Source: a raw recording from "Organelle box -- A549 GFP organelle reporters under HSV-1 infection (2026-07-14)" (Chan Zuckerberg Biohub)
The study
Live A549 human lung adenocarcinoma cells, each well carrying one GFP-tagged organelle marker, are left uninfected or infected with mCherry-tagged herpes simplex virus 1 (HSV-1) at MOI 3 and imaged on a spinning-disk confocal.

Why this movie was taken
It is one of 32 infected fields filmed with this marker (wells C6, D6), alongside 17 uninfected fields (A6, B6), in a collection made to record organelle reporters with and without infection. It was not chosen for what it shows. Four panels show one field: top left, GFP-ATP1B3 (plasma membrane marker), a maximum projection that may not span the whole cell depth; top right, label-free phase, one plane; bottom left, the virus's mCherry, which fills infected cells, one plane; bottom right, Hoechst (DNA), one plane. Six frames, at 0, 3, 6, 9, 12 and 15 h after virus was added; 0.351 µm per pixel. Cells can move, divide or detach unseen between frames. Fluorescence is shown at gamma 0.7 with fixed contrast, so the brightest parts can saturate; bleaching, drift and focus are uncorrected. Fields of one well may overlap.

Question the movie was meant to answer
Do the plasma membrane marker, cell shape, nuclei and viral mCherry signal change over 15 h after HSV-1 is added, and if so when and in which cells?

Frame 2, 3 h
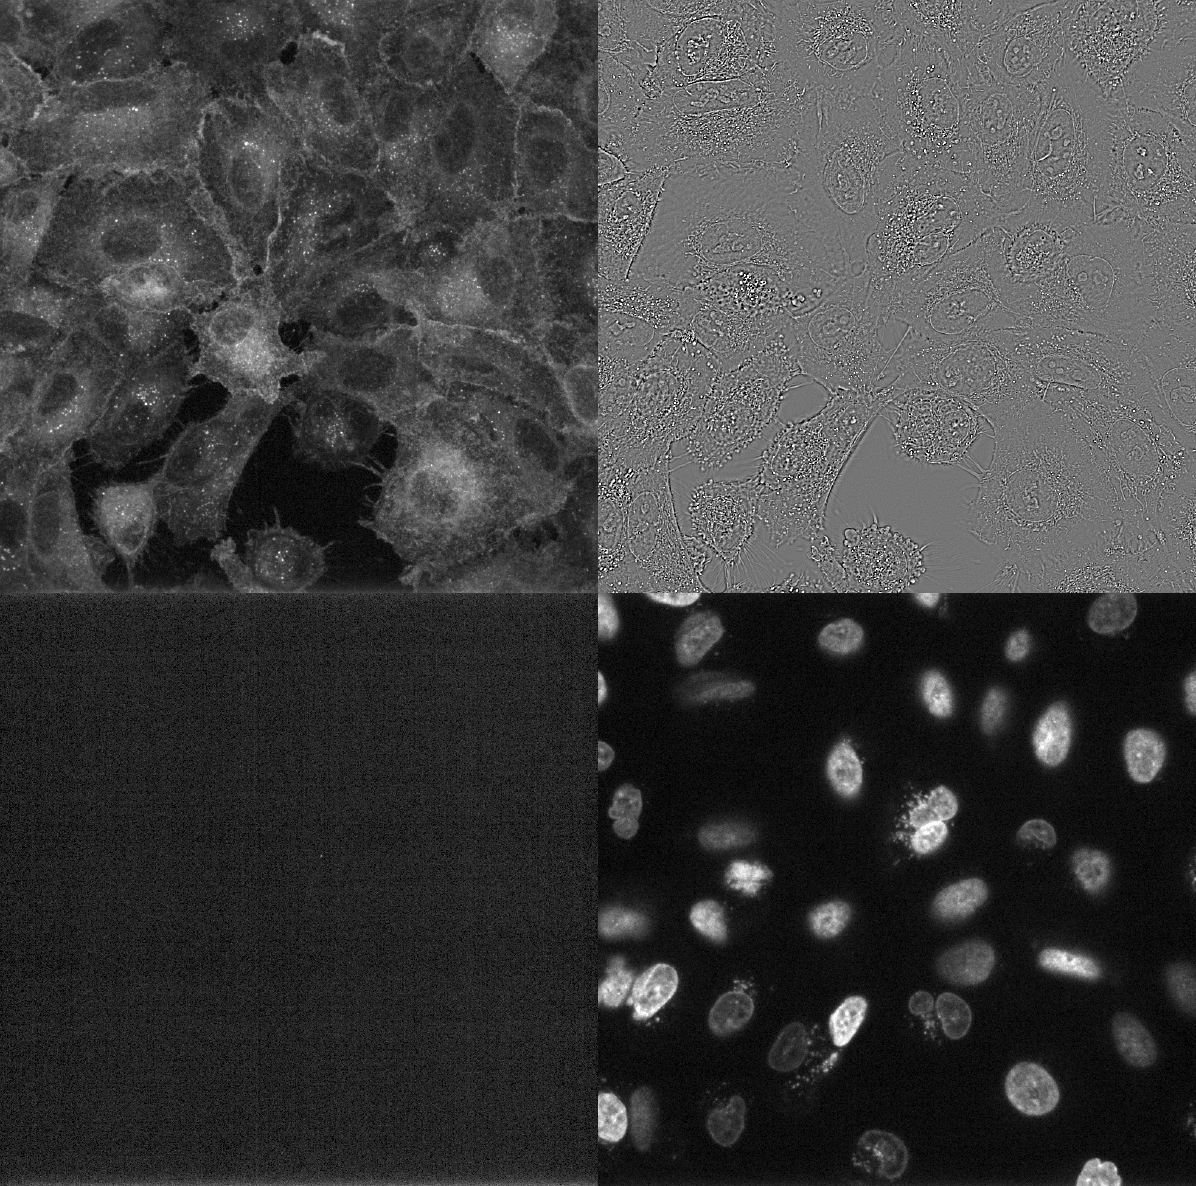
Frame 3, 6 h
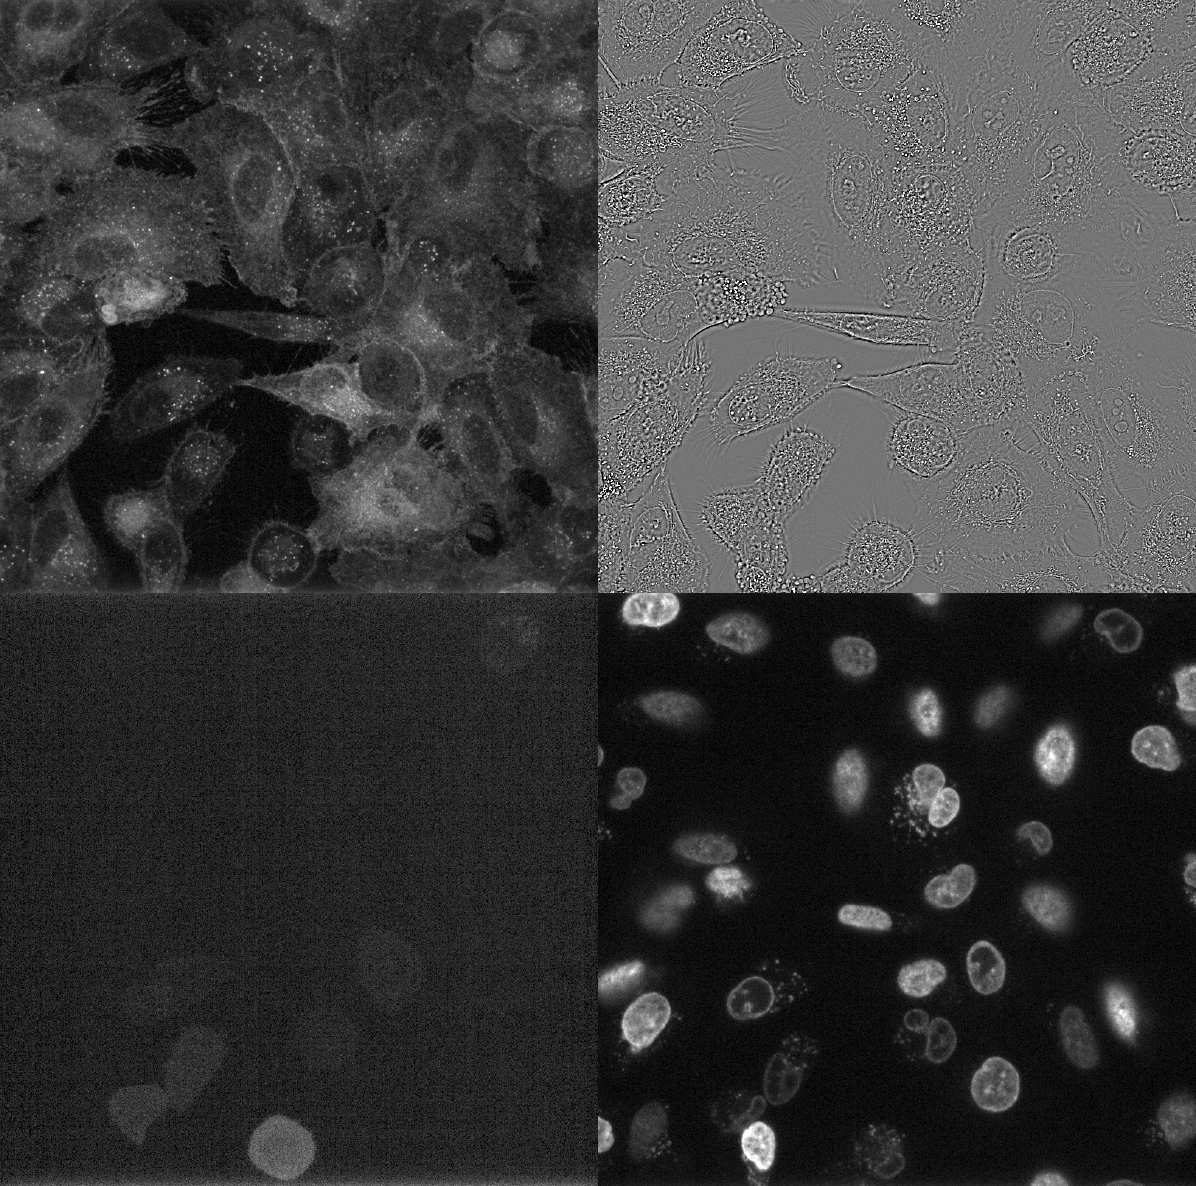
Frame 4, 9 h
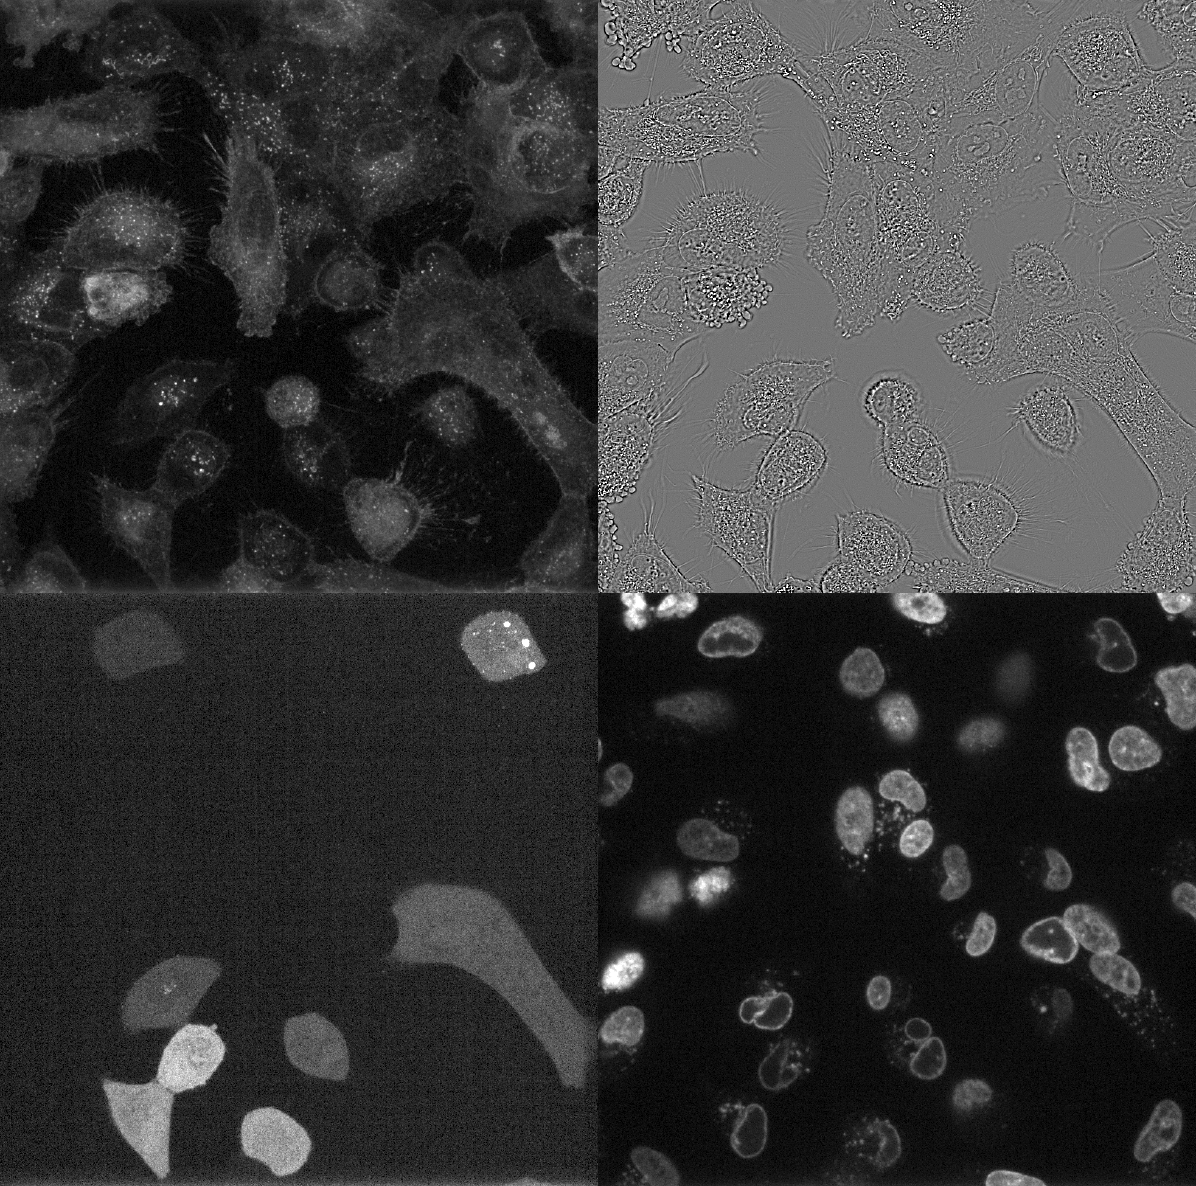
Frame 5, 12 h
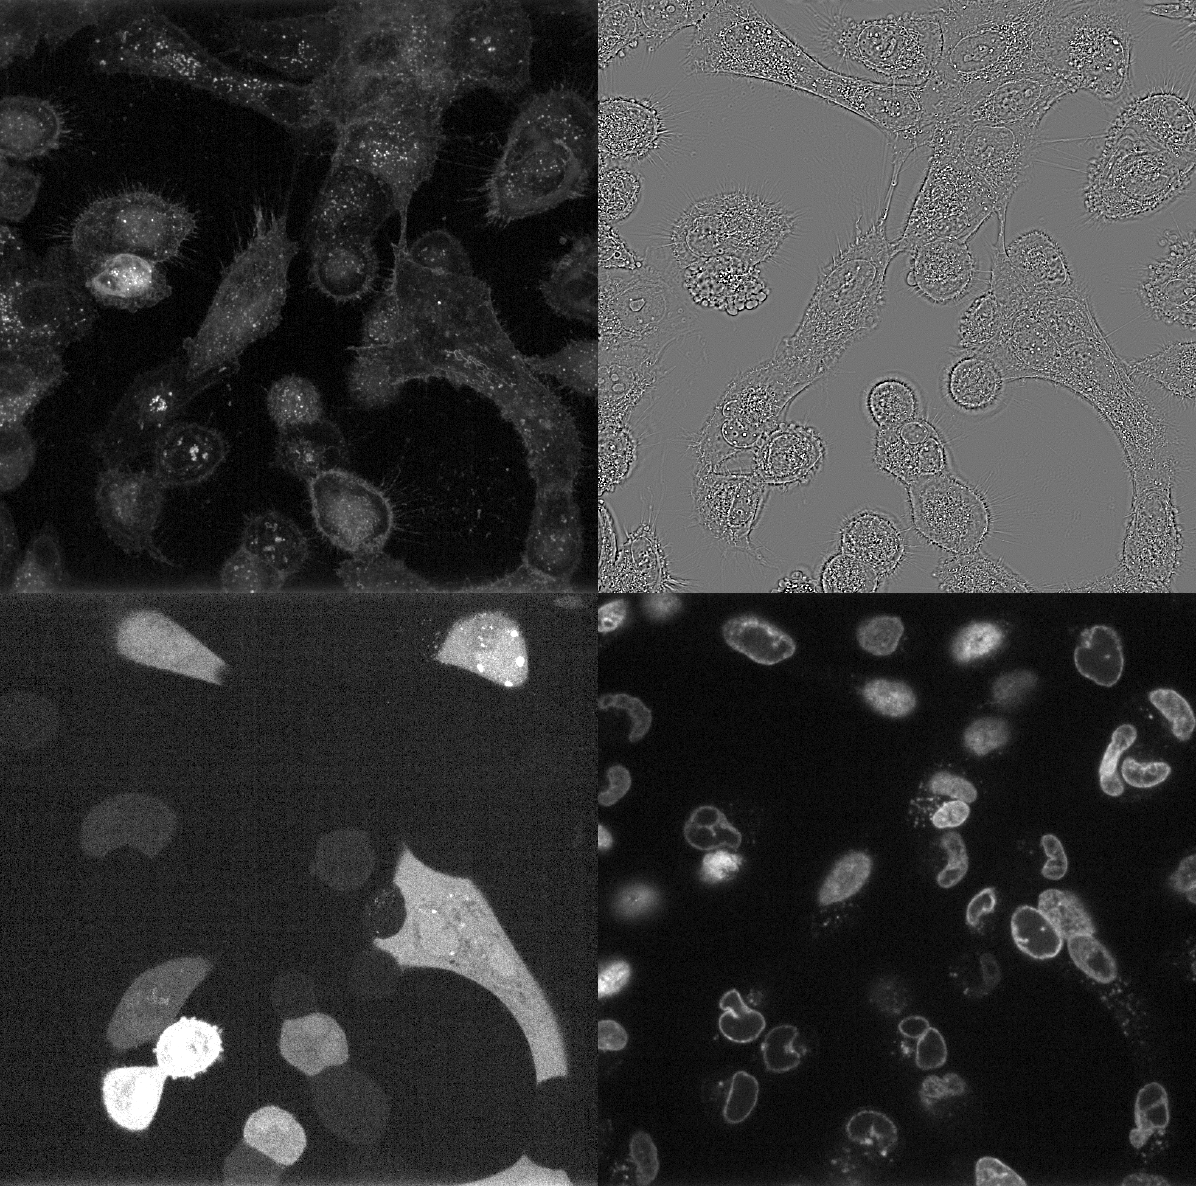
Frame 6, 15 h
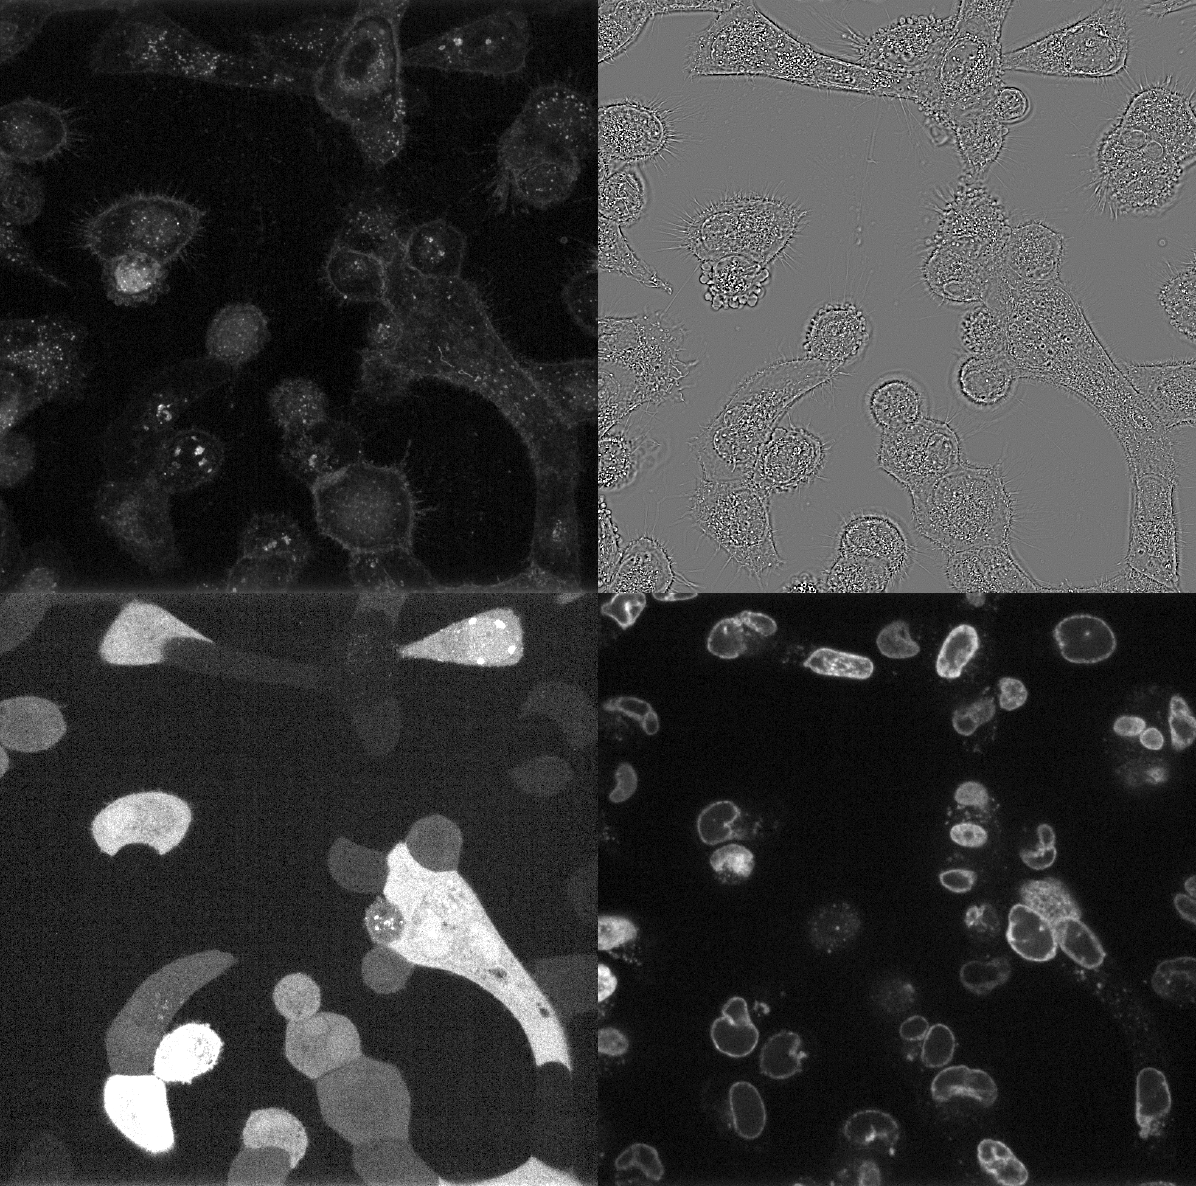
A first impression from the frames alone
A neighbour of the syncytium carries mCherry puncta before its cytoplasm fills with reporter. Frames: at 12 h this cell's cytoplasm is close to background but holds several discrete mCherry puncta. By 15 h the puncta are larger and brighter and a diffuse signal has appeared. Most other new expressors turn on with an even, diffuse signal and no puncta. Established: expressed soluble mCherry should fill a cell. Inference: the first material may have come from the neighbour, as engulfed or trogocytosed cytoplasm, membrane fragments or taken-up virus, with the cell's own expression following. Reporter aggregating in a failing cell, or puncta of the syncytium lying over or under the cell, are alternatives. The notes do not describe this cell's puncta.

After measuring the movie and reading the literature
Viral specks mostly over the cell's own nucleus
A small cell beside a giant infected cell shows red specks while it is only faintly red overall, but most lie over its own nucleus and some similar cells sit far from any glowing neighbour, so the specks are more likely the cell's own viral product than material taken from next door, though this was not tested directly.

What could not be tested comes first: the identity of the tagged protein, the depth of the specks, and whether material moved between cells. The cause is therefore inferred. One test I could add, an automatic census, weakened my reading.

Herpes simplex assembles its capsids in the nucleus, so the position of the first mCherry specks matters. The first reader saw specks in a small cell nestled against a bright multinucleate cell and suggested they came from it.

The specks are real. At 9 h the cell is at background. At 12 h it holds 5-8 faint puncta where 0.02 would be expected from noise, and 0 of 6 equally dim patches hold any. By 15 h they are larger, partly saturated, and the cell has filled. But weak diffuse signal is already present at 12 h (51-52 vs 41, glare 38-40), so puncta do not clearly precede expression. And 7 of 8 lie inside the cell's own Hoechst outline (p=0.057), or 5 vs 0 in the surrounding ring. By 15 h most are outside a broken nucleus (2 of 11 inside).

Dim cells with puncta occur in 4 of 4 infected movies and in 0 of 514 uninfected nucleus-frames. Three sit 33, 50 and 86 µm from any filled cell in the plane, so visible contact is not required. Three other cells show speckle filling the nuclear interior at 12 h. Yet the census finds the nucleus denser than its surround in only 11 of 16 first appearances (p=0.21; 13 of 22 to 8 of 9 across thresholds), and only 2 of 10 hand-picked cell-frames show a significant excess. Nuclear onset is a tendency, clear in some cells and absent in others.

The likeliest account is each cell's own viral product gathering in nuclear foci, with cytoplasmic granules as well (about 65%). It resembles the single, grainy, aggregate sequence of VP26 (PMC3432071, opened), but that mCherry marks capsids here is a guess. Lysosomal capture of the cell's own mCherry (15%) and neighbour transfer (10%) remain. That paper also saw particles reach a neighbour's nucleus.

Imaging limits: mCherry and Hoechst are single slices, so projection did not create the overlap, but axial blur or material above or below the nucleus could. Downsizing and gamma 0.7 change apparent size and brightness, not presence. GFP is a projection and was not used. Three-hour gaps hide the order of events. What is left as new is small: early focal and even-filling cells coexist in this infection, for an unknown reason.

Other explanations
(a) Engulfed or trogocytosed neighbour material, about 10%: for, this cell touches the syncytium, one speck lies at the contact, and 5 of 16 census cells are not nucleus-denser. Against, nuclear position of the index puncta; three puncta cells 33-86 µm from a filled cell. Donors out of plane, detached or out of field are not excluded.
(b) The cell's own mCherry in lysosomes or autophagic bodies, about 15%: fits ring and cytoplasmic granules; does not predict nuclear speckle. No lysosome marker here.
(c) Inoculum or incoming virions, about 3%: no infected nucleus with 3 or more puncta at 0 or 3 h.
(d) Aggregation or autofluorescence in a failing cell, about 5% for the 12 h specks: index nucleus breaks up by 15 h, but other speckled cells keep intact nuclear outlines. Uninfected controls are not dying, so they do not test this fully.
(e) Syncytium process over or under the nucleus, about 2%: needs z.
(f) Mixed virus stock (structural fusion plus free mCherry): a variant of the best explanation that would explain two patterns; untested.

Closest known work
PMC3432071 (opened) is nearest: VP26 in HSV-1-infected Vero nuclei goes none, single, grainy, aggregate over 4-12 h, with cytoplasmic capsid dots. Same: nuclear speckle, larger foci, cytoplasmic puncta, cell-to-cell variation. Different: fixed Vero cells, known tag, no even whole-cell fill as the common pattern. It also reports tagged particles spreading from a transfected cell to a neighbour's nucleus, so a nuclear position alone does not fully exclude incoming virus.
PMC5977239 (opened by keyword): VP26-mNeonGreen HSV-2; cytoplasmic puncta, nuclear fluorescence and sometimes whole-cell signal; notes nuclear aggregates and reversion to non-fluorescence with earlier HSV-1 tags.
Abstracts only: PMC3116869 (VP26-mRFP pseudorabies in nuclei); PMC7948757 (dual-fluorescent HSV-1 stages); PMC3931630 (mCherry tags in lysosomes).
Left as new: only that dim focal cells coexist with evenly filled cells in this A549 infection; no paper on HSV-1 reporter transfer between epithelial neighbours was found.

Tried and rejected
First automatic census gave nucleus-denser in 41 of 51 cell-frames, p=1e-5. Rejected: it let in bright filled nuclei whose noise makes false peaks and counted cells repeatedly. The corrected one (nucleus dim too, first appearance only) is far weaker and is the one reported; its rings may include a neighbouring cell, and nuclei cut by the field edge or faint in Hoechst are poorly outlined.
GFP-to-mCherry and Hoechst-to-mCherry whole-frame correspondence: mixed. GFP above its shifted null at main 12 h (18.0 vs 13.9) and 15 h (19.5 vs 11.7), below it at C6_2 12 h (13.6 vs 17.0); no conclusion. Overlap of puncta with GFP is therefore not excluded.
Whole-frame puncta counts in infected fields include syncytium edges. No census of focal versus even onset per infected cell was made, so 'most fill evenly' is visual.

